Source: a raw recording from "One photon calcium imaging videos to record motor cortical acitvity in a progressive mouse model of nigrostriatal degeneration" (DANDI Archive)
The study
The authors image primary motor cortex (M1) repeatedly in freely moving MitoPark mice, which progressively lose nigrostriatal dopamine neurons, and in control mice, during a reach-to-grasp task.

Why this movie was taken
It is one of many recordings across animals and ages, not chosen for its content. It shows MitoPark mouse ncb2067 at the 16-week age point; sex is not recorded. Cells are listed as layer 5 corticospinal neurons, expressing viral CaMKII-GCaMP6f (brighter when calcium rises), in M1 opposite the dominant paw, viewed from the side through a prism lens with a head-mounted one-photon microscope. Left: fluorescence with out-of-focus glow; any blood vessels look dark. Right: same field, local dF/F minus its 25 px blur, zeroed at each pixel's 25th percentile, -0.4% (black) to +5.5% (white); active neurons appear as bright spots, but vessel edges can also show. The right panel hides field-wide changes. Recorded at 20 Hz, 7 raw frames averaged per frame (about 0.35 s), so brief events are blurred; 171 frames, 0 to 59.45 s, excerpted from a longer session. No motion or bleaching correction. Reach times and scale are not given; orientation may be rotated or mirrored.

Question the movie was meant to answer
Which cells in the field change in calcium signal during this minute, when, and how often or together?

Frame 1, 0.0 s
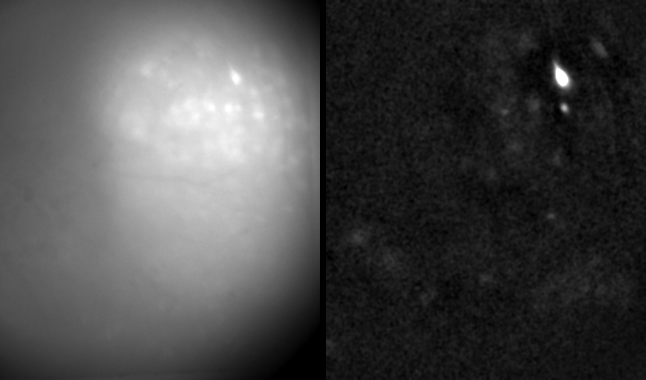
Layer 5 corticospinal neurons carry motor cortex output to the spinal cord, combining input on their dendrites into spike trains that help shape reaching and grasping. Each burst of spikes opens voltage-gated calcium channels, and GCaMP6f brightens as calcium enters, then dims over some hundreds of milliseconds as pumps and buffers clear it. In MitoPark mice, mitochondrial failure gradually kills midbrain dopamine neurons. In earlier work striatal dopamine began to fall by 12 weeks, while cortical dopamine did not drop significantly until 24 weeks [PMC3744561], so at 16 weeks M1 is probably affected mainly through basal ganglia-thalamic loops rather than by losing its own dopamine. This minute alone cannot show that effect. The recording asks which cells fire, how often, and whether together.

At the start, activity is sparse. One neuron is already in a strong calcium transient, saturating the dF/F display; its teardrop body tapers at one end, probably into the base of its apical dendrite, which would point toward the pia. A smaller spot beside it is moderately active, either a second cell or perhaps a process of the first. The clustered cells nearby glow in raw fluorescence yet barely register as change, so they are labelled but near their own baselines. A thin dark vessel crosses the tissue beside the cluster. Whether the animal is reaching is unknown.

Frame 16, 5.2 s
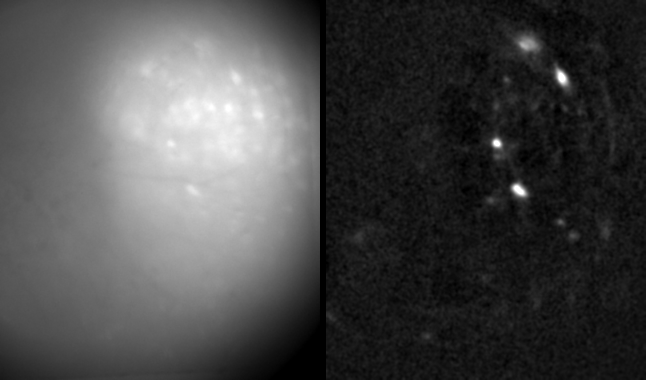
Activity passes from one small set of corticospinal neurons to another, with no sign of the whole population firing together. The teardrop neuron stays strongly active but dims in raw fluorescence. Its calcium outlasts a single GCaMP6f transient, so it is probably still spiking at a falling rate. Its small neighbour fades almost to baseline over the same seconds, which does not settle whether it is a separate cell.

A neuron beyond the vessel brightens by 1.7 s, then declines over about three seconds, again suggesting a tapering spike train. Between 4.2 and 5.2 s two others rise sharply, one at the cluster's lower edge and one just across the vessel, both also visible in raw fluorescence. The latter had weak activity earlier. A diffuse patch near the teardrop neuron strengthens too, probably an out-of-focus cell.

Their near-coincidence could reflect shared cortical or thalamic input, perhaps tied to movement, but one pairing could be chance.

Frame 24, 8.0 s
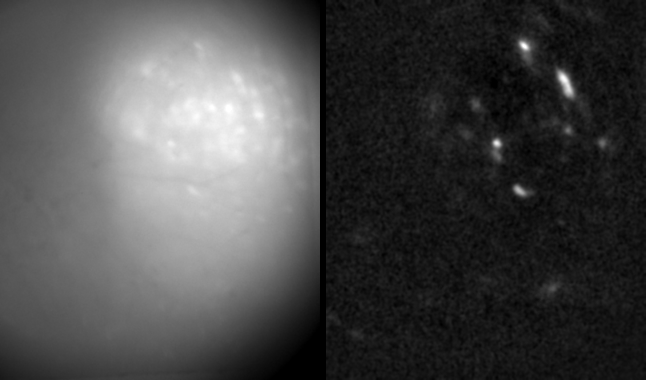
The two neurons that rose together, at the cluster's lower edge and just across the vessel, also wind down together. Both peak near 5.9 s and fall to half by about 7.8 s. A GCaMP6f transient after a short burst halves in roughly 0.3 s (measured in CA1 dendrites, PMC5138832), so each probably kept firing at a falling rate, unless calcium clears slowly in these cells. Matching onset, peak and decline make shared drive somewhat more plausible, though one episode is still weak evidence.

The teardrop neuron dims steadily, to about a third of its opening level by 8.0 s. From about 6.3 s a second signal rises at its blunt end, opposite the taper. It grows while the teardrop's own calcium falls and does not lie where the apical dendrite should, so a neighbouring neuron has probably joined in. The patch nearby resolves into a compact bright spot as its halo fades, so an in-focus neuron probably lies there, perhaps overlapping the out-of-focus cell suggested earlier.

Weaker cells take turns: one in the cluster brightens briefly near 7.0 s, others at its outer edge and far beyond the vessel by 7.7 s. Activity remains sparse and staggered.

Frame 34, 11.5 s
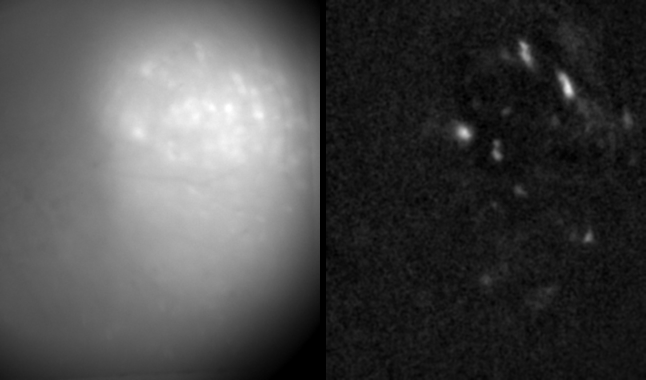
Activity hands over to a new corticospinal neuron at the cluster's outer edge, while the earlier pair keeps declining. The new cell's calcium builds from about 8 s to a peak near 10.8 s, with a matching bright spot in raw fluorescence, then eases slightly by 11.5 s. GCaMP6f can rise faster than this, so its spike rate probably ramped up over two to three seconds.

The neuron at the cluster's lower edge fades, but an adjoining spot overtakes it by 9.1 s before dimming too. Back-propagating spikes usually raise calcium in a soma and its proximal dendrite nearly together, so this lag favours two neighbouring cells, without proving it. The neuron just across the vessel sinks to a weak signal.

The source at the teardrop neuron's blunt end steps up again after 8.7 s and peaks at 9.8 s, outshining the teardrop. The teardrop's own calcium keeps falling throughout, to less than a fifth of its opening level by 11.5 s. These opposite trends fit two overlapping cells better than one cell and its dendrite. The compact spot nearby gains a second lobe from 10.8 s, either a dendrite or a neighbour. Another small cell beyond the vessel starts late. These staggered onsets argue against a shared population burst.

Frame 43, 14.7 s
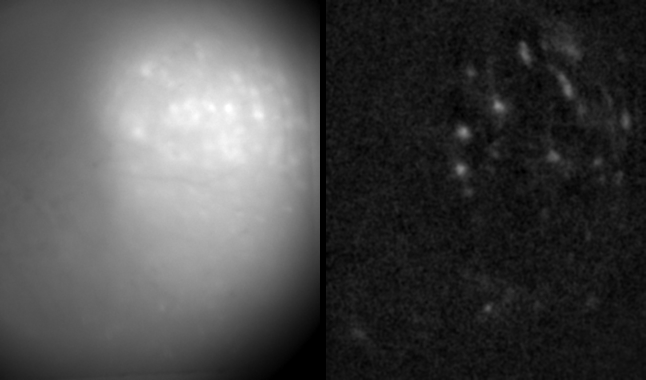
The active set turns over again: neurons that had been firing wind down as a new, weaker group joins. The teardrop neuron, its blunt-end neighbour and the two-lobed spot near them fade gradually, a falling spike rate rather than an abrupt stop. The neighbour now supplies most of that elongated signal, and the teardrop is close to baseline. The lobes of the other spot dim together, as one cell's soma and dendrite would, though two neighbours remain possible. The outer-edge neuron brightens again around 12.6 s before declining, so its earlier easing was not the end of its train. The cells at the cluster's lower edge approach baseline.

Two cells beyond the vessel and one at the cluster's far side show short, staggered episodes. From 13.6 s a neuron near the outer edge rises and fades while another builds beside the outer-edge cell; two within the cluster appear between 14.0 and 14.7 s. This tighter grouping could reflect shared input, but the signals are modest and most labelled cells stay quiet. Curved, diffuse streaks along the cluster's far side may be out-of-focus dendrites or slight tissue motion, so I would not count them as cells.

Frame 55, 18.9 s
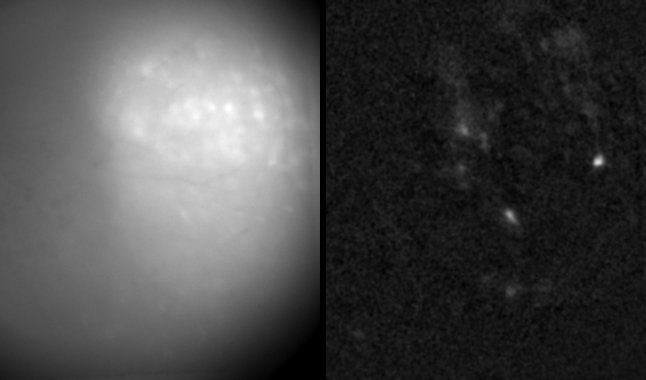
Corticospinal activity thins almost to a lull, then passes to different neurons. One cluster neuron peaks near 15.4 s and halves in under two seconds, consistent with a tapering spike train. From 15.0 to 15.7 s a thin process reaches from it in the direction of the teardrop neuron's taper, probably its apical dendrite filling with calcium. The outer-edge neuron dims. The cell beside it falls nearly to baseline by 16.4-16.8 s but brightens again at 17.1-18.2 s, so it probably fired a second, separate burst. An elongated source between these cells rises abruptly, peaks at 17.1 s and leads that second burst by about half a second. It could be a soma with its proximal dendrite, and the overlap allows, but does not establish, shared input.

By 18.9 s two well-separated neurons are active, both visible in raw fluorescence: one at the cluster's far lower side, already weakly active from 17.8 s, and one across the vessel that was quiet at 18.2 s. Their staggered starts suggest separate recruitment. A diffuse haze appears near the outer edge, perhaps out-of-focus processes or a slight focus shift, while the far-side streaks fade without settling their origin.

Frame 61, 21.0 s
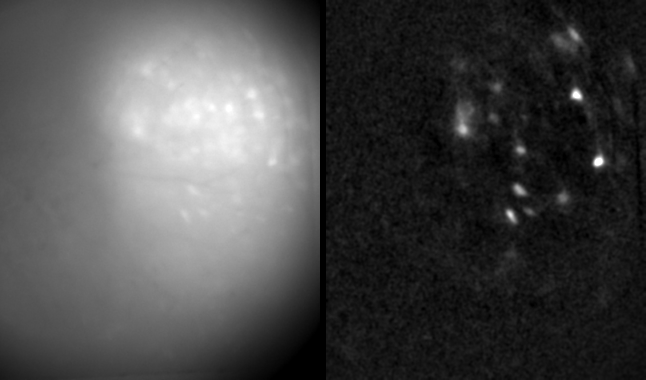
The lull ends as corticospinal neurons join within about two seconds, the broadest co-activation described so far. Beside the already active neuron across the vessel, two neighbours rise together at 19.6 s. All three appear in raw fluorescence, but the original cell dips while its neighbours strengthen, so they do not simply share one firing pattern. A far-side cluster neuron also starts by 19.6 s and saturates the display by 20.3 s. From 20.6 s, weaker cells near the vessel and elsewhere in the cluster follow.

The two neurons active at 18.9 s both dim, then brighten again by 20.6-21.0 s, suggesting renewed spiking. Overlapping recruitment makes shared input more plausible, perhaps related to movement, but the staggered onsets argue against one synchronous volley.

A faint curved strand brightens briefly near 20 s between the far-side neuron and the active cell below it. It runs away from the upper cell's likely apical side, so it may be the lower neuron's dendrite or slight tissue motion. The outer-edge haze returns with the spot beneath it, favouring nearby processes or an out-of-focus cell over focus shift alone.

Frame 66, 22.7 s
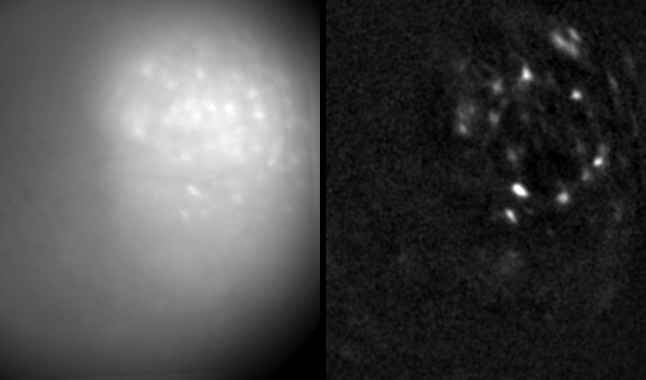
The co-active group reshuffles and keeps growing instead of ending together, so any shared input is reaching these corticospinal neurons unevenly. About eleven sources are strongly active from 21.7 s, against about eight at 21.0 s. The trio just across the vessel splits: one neuron saturates the display by 22.4 s and brightens in raw fluorescence, its elongated neighbour slowly weakens from about 22.0 s, and the smallest fades. Another neuron on that side of the vessel climbs from 21.7 to 22.4 s, then eases.

Within the cluster, the two strongest far-side neurons decline gradually, as spike trains slow, while a previously quiet cell appears at 22.0 s and strengthens through 22.7 s, probably with increasing spiking. Small sources also emerge beside the lower far-side neuron. At the far upper margin, one elongated source peaks at 21.3 s and fades while its neighbour brightens. These opposite trends favour two active cells, probably out of focus, over one moving edge. At the outer edge, spot and haze fade together, again favouring a cellular source.

The far-side strand fades while the neurons at both its ends are still bright, and paired bright and dark curves appear nearby, so tissue motion probably contributes to the thin structures there.

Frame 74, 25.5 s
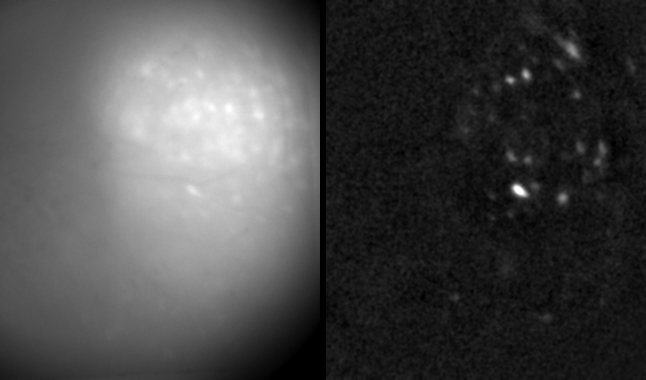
The broad co-activation reaches its greatest extent near 23-24 s, then shrinks, mostly through gradual decay, while individual corticospinal neurons still join. About eleven sources are strongly active through 24.5 s and about seven by 25.2 s. The brightest neuron just across the vessel saturates the dF/F display throughout, but its raw fluorescence shows a second climb to a peak at 24.5 s, so it has probably spiked repeatedly. Its elongated neighbour halves by 23.8 s, is nearly at baseline by 25.2 s and disappears from the raw view, making their different firing patterns clearer.

The cluster neuron that appeared at 22.0 s peaks near 23.4 s. A cell beside it, quiet then, is strongly active by 23.8 s, matches or exceeds it by 24.1-24.5 s, and then both weaken. This staggered rise favours two neighbouring neurons, possibly with overlapping input.

On the far side, the upper neuron dims progressively. As the lower one declines, a nearby cell rises within about 0.7 s to a peak at 23.8 s and fades over the next two seconds, while an adjoining source strengthens around 24.5 s. The second elongated source at the upper margin peaks at 24.1-24.5 s, long after its neighbour has faded. These local handovers look more like differently timed inputs than a shared stop signal, though reach timing is unknown.

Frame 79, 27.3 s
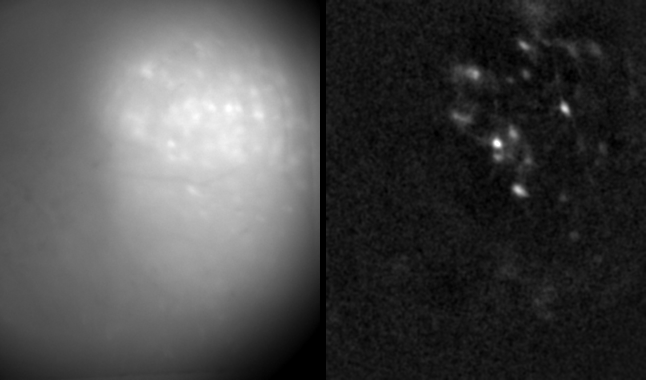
Corticospinal activity regroups: as the previous co-active cells wind down, a new set ramps up within about a second. The neuron just across the vessel stays strong but dims by 27.3 s, and its more distant neighbour, the two mid-cluster cells and the far-side group fade gradually, so their spiking is probably slowing.

Near the cluster's lower edge, one source rises from 25.9 s and peaks around 26.6 s. Beside it, the lower-edge neuron that was active at 5-8 s starts to fire again at 26.6 s, overtakes it by 26.9 s and saturates the dF/F display by 27.3 s, standing out in raw fluorescence while the first weakens. These opposite trends favour two neurons over a soma and its dendrite. The small neighbour of the teardrop neuron climbs over the same 0.7 s while the teardrop stays silent, so it is a separate cell. A third source joins beside the lower-edge pair.

In its first episode the lower-edge neuron peaked together with the one just across the vessel; now that partner is already declining, so their earlier match was not a fixed coupling. The new overlap across separated cells still makes shared input, perhaps movement-related, plausible. Diffuse patches at the cluster's opposite margin strengthen too, probably from out-of-focus cells or processes, but the thin strands appearing at 27.3 s could be active dendrites or slight tissue motion.

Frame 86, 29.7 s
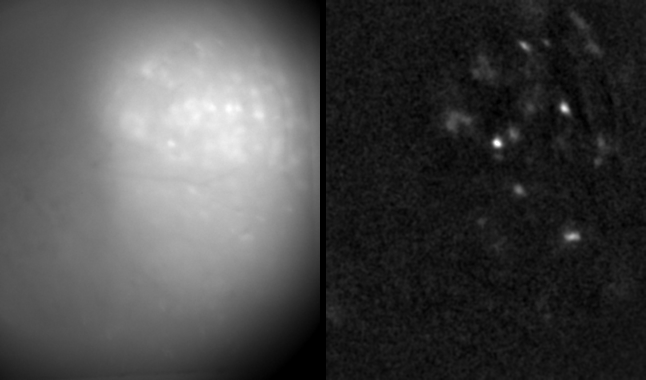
The regrouped set of corticospinal neurons reaches the most synchronous moment so far, then breaks up at different rates. At least seven separated sources peak together at 28.0 s after climbing over about a second: the lower-edge neuron, the cell beside it, the tapering neuron deeper in the cluster (the teardrop's small neighbour), the compact spot active at 5-13 s and several margin patches. Quiet cells nearby do not change and the tissue stays in place, so shared input is more likely than motion or refocusing. From there the lower-edge neuron loses about 40% of its signal by 29.7 s and the tapering neuron about a third, although both remain bright, while the cell beside the lower-edge neuron halves and the patches fade faster. The partner that the lower-edge neuron overtook stays weak, which further favours two cells. The neuron just across the vessel declines steadily, as its spike train probably winds down.

Farther beyond the vessel, another neuron climbs from 28.7 to 29.7 s and emerges in raw fluorescence. Its late, roughly one-second rise suggests separate recruitment with accumulating spikes.

Thin strands beside the tapering neuron are clearest at 28.0 s but largely gone by 28.7 s, though its soma stays bright. Brief dendritic calcium is possible, but paired bright and dark streaks on the far side at 29.7 s make slight tissue motion likely there.

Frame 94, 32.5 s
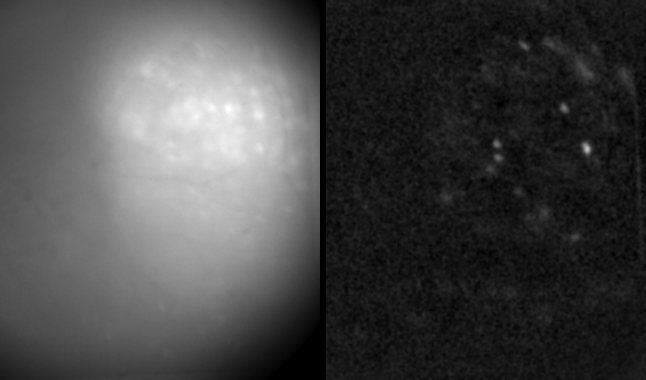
Most of the active corticospinal set winds down, while two separated sources fire a brief, nearly coincident episode. A far-side cluster neuron is weakly active at 30.8 s, saturates the dF/F display by 31.5 s, peaks near 31.8 s and is still the brightest cell at 32.5 s, with a matching spot in raw fluorescence. Over the same 0.7 s, the weak source adjoining the lower-edge neuron brightens and overtakes it, then both fade. This renewed divergence again favours two cells, and the paired onset allows shared input, though it could be chance.

The neuron farther beyond the vessel loses more than half its signal between 29.7 and 30.8 s, then lingers at a weak level through 32 s, so its main burst was short but some firing may have continued. The tapering neuron and the one just across the vessel dim gradually, as slowing spike trains would.

A diffuse patch at the upper far side is present by 30.4 s, peaks at 30.8 s and fades slowly, perhaps an out-of-focus cell. By 32.5 s, however, a long thin streak follows the tissue edge, so slight motion probably contributes to the late, faint patches and perhaps some dimming.

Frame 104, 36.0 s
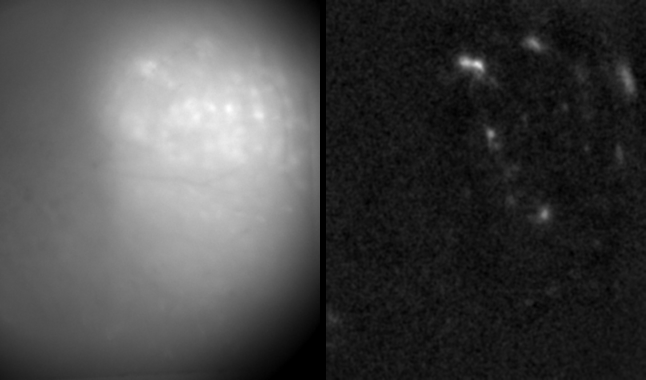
The corticospinal population passes through another lull, then recruits a different set. The far-side neuron, the tapering neuron and the lower-edge pair all fade gradually through 35.0 s, as their spiking probably slows; by 36.0 s the far-side cell is barely detectable.

Along the cluster's upper-left margin, a two-lobed source emerges from diffuse signal near 34.3 s, is distinct by 35.0 s and nearly saturates the dF/F display by 36.0 s, with matching brightening in raw fluorescence. The slow climb suggests accumulating spikes. Its lobes rise together, which fits a soma with its proximal dendrite, though two co-active neighbours remain possible. A neuron across the vessel and a source just beside the old lower-edge pair strengthen from 35.3 s, about when the margin source is climbing fastest, so shared input is plausible. A smaller source across the vessel brightens weakly twice, near 33.6-33.9 s during the lull and again at 35.3 s, with a dip to about half between, so it probably fired two short bursts.

Elongated patches at the far tissue edge brighten amid shifting streaks, so motion or focus change may contribute, and I would not count them as cells.

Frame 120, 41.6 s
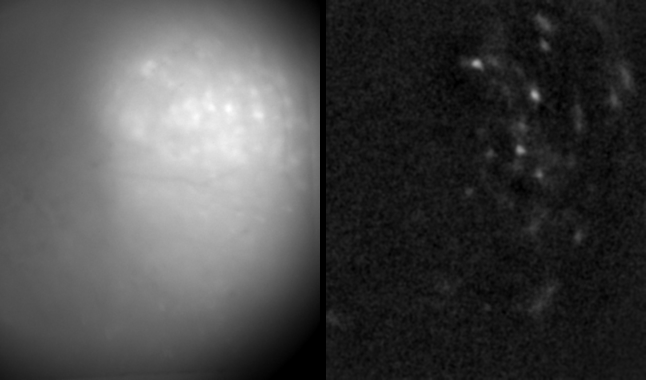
Corticospinal activity passes to other neurons while the two-lobed margin source winds down. One of its lobes peaks at 36.4 s and is down by about half within a second, with a small revival at 38.5 s. The other keeps climbing to a peak at 37.8 s and stays at display saturation until about 39 s before declining slowly. This divergence makes two neighbouring neurons more likely than a soma and its dendrite, although dendritic calcium can also clear faster than somatic calcium. The source beside the old lower-edge pair is almost gone by 37.4 s, and the neuron across the vessel peaks at 36.7 s and fades from 37.1 s, so their possible shared onset brought no shared ending.

Within the cluster, two adjacent sources appear by 37.8 s. One strengthens to a peak at 38.5 s while the other weakens; their balance reverses at 39.5 s, and then the first fires again at 40.9 s, favouring separately driven cells. The small source across the vessel peaks near 38 s and again, equally, near 40.9 s, but from points a fraction of a cell width apart, so this may be one cell bursting twice or two overlapping neighbours.

By 41.6 s several lower-cluster sources have emerged together. Shared input is possible, but altered vessel contrast and an adjoining dark patch mean motion may contribute.

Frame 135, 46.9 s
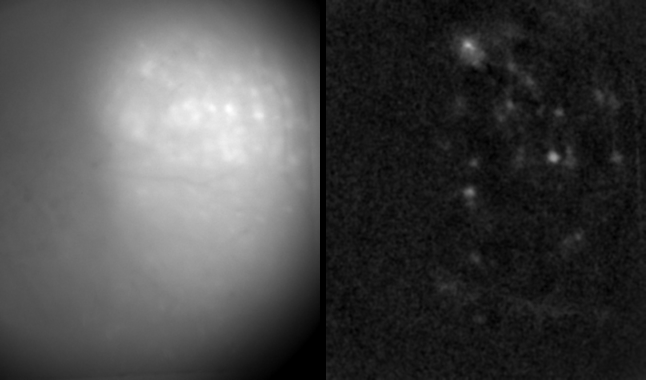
Three separated sources peak almost together near 42.3-42.7 s, then go their own ways, so any shared input does not set how long each corticospinal neuron keeps firing. One lower-cluster neuron already active at 41.6 s saturates the dF/F display, and another across the vessel rises sharply, the same neuron beyond the vessel that fired at about 2 s; both emerge in raw fluorescence, which favours real spiking over motion. The second halves within about a second, a short burst, whereas the first dims over about two seconds. An elongated far-side source also fades slowly, but streaks there keep its identity uncertain.

Beside the lower-cluster neuron, another cell builds unevenly from 43.4 to 45.1 s, dips at 46.2 s and brightens again at 46.9 s, suggesting renewed firing. Near the vessel at the cluster's outer side, a previously silent neuron rises within about 0.7 s to become the brightest cell in the field at 45.8 s and halves in under a second, one of the briefest bursts of the minute so far. The small source just across the vessel is active at 44.1 s, silent by 45.1 s and active again at 46.5-46.9 s from a slightly offset point, so one cell fired twice or two overlapping cells took turns.

As the margin source fades, an adjoining diffuse patch strengthens around a brighter core, probably a different, partly out-of-focus cell. Faint edge streaks at 46.9 s make the weakest new patches less reliable.

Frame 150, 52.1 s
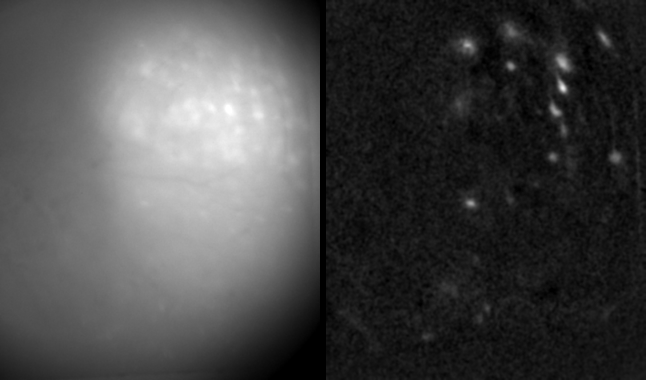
A new group of corticospinal neurons on the cluster's far side takes over as the longer-active cells wind down. One elongated source builds from 48.3 to 50.4 s and stays strong. Below it, a cluster neuron bursts briefly at 47.6 s, weakens by 49.3 s and brightens again from 50.0 s. At 51.1 s that signal is about as strong but has spread toward the pial side, so a dendrite has filled or an overlapping neighbour has joined. A source between them bursts at 49.0-49.3 s, fades by 51.1 s, then climbs steeply again and is close to display saturation at 52.1 s. These staggered, repeated peaks favour separately timed spiking despite any shared input.

At 51.1 s thin strands extend from that cluster neuron, perhaps dendrites filling with calcium, and by 52 s a cell near the far edge shows a long process running the same way. The lower-cluster neuron stays round, so uniform motion smear is less likely, but local movement remains possible.

Across the vessel, two adjoining spots share activity at 47.6 and 50.4 s, but the upper dominates at 49.7 s and the lower at 52.1 s, favouring two neurons. The core beside the old margin source, not that source itself, saturates from 47.9 until about 50.4 s, then fades, as does the lower-cluster neuron, while several separated sources join by 52.1 s.

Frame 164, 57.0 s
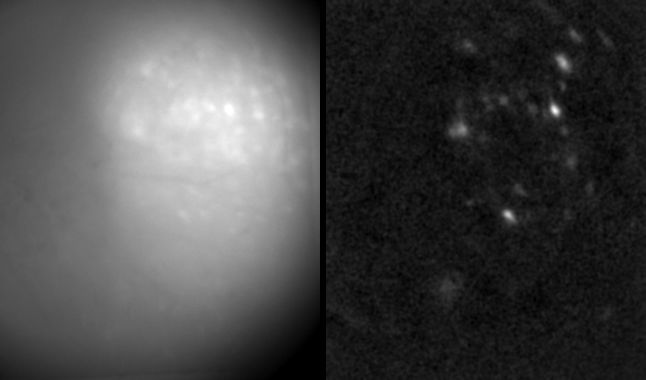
Neighbouring far-side corticospinal neurons take turns at the peak, then wind down, while cells elsewhere start again. The middle source saturates the dF/F display from 52.5 to 53.5 s, peaks near 53 s and then fades. The elongated source above it peaks near 53.9-54.2 s before dimming slowly. The cluster neuron below strengthens again by 54.6 s, as does a smaller cell beneath it, but that partner soon fades while the cluster neuron dips and brightens again at 56.7-57.0 s. Their overlap allows shared local input, but the unequal durations favour separately driven cells over a wave moving through the row. A faint process still extends from the cluster neuron after the edge streaks weaken, modestly supporting a dendrite.

Across the vessel, the upper of the two adjoining spots rejoins the lower by 53.9 s, then both decline. The neuron just across the vessel, silent for about 25 s, fires again and peaks near 54.9-55.3 s. Its elongated neighbour from the 19-25 s group, quiet in this interval, rises from 56.3 to 57.0 s, probably a rapid spike burst. The two were active together earlier but now fire about two seconds apart, so they can be recruited separately. A source at the cluster's opposite margin, beside or overlapping the outer-edge neuron active near 10.8 s, starts slightly earlier; it and the elongated neighbour also emerge in raw fluorescence, supporting real calcium rises.

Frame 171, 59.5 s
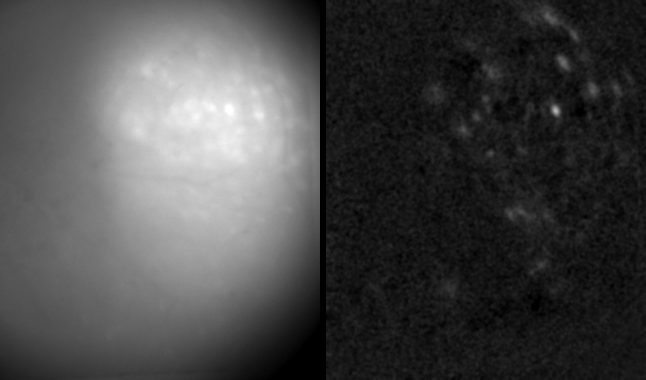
The latest corticospinal group winds down while a few weak cells join, so the minute ends without a population-wide burst. The elongated neuron across the vessel peaks at 57.7 s, halves by 58.8 s and is down to about a third by 59.1 s, so its spiking probably stopped or slowed soon after the peak. A small source farther beyond it is active only from about 57.4 to 58.1 s.

The opposite-margin source and the far-side cluster neuron both show thin processes extending in the same direction, clearest at 57.7-58.1 s. They run the way the teardrop neuron tapered, as apical dendrites should in a side view of layer 5, though motion may stretch them. At 58.4 s at least three small cells in a row between these two brighten together within a single frame, then fade over about a second. They were also weakly active together near 55 s, so shared input is plausible, though a brief focus shift could mimic so abrupt a start. The margin source eases meanwhile. The cluster neuron dims but remains brightest.

At 59.5 s, edge streaks and dark patches make late, diffuse signals unreliable. Overall, activity was sparse, with overlapping starts but mostly independent endings; without reach times or controls, it cannot be tied to movement or dopamine loss.

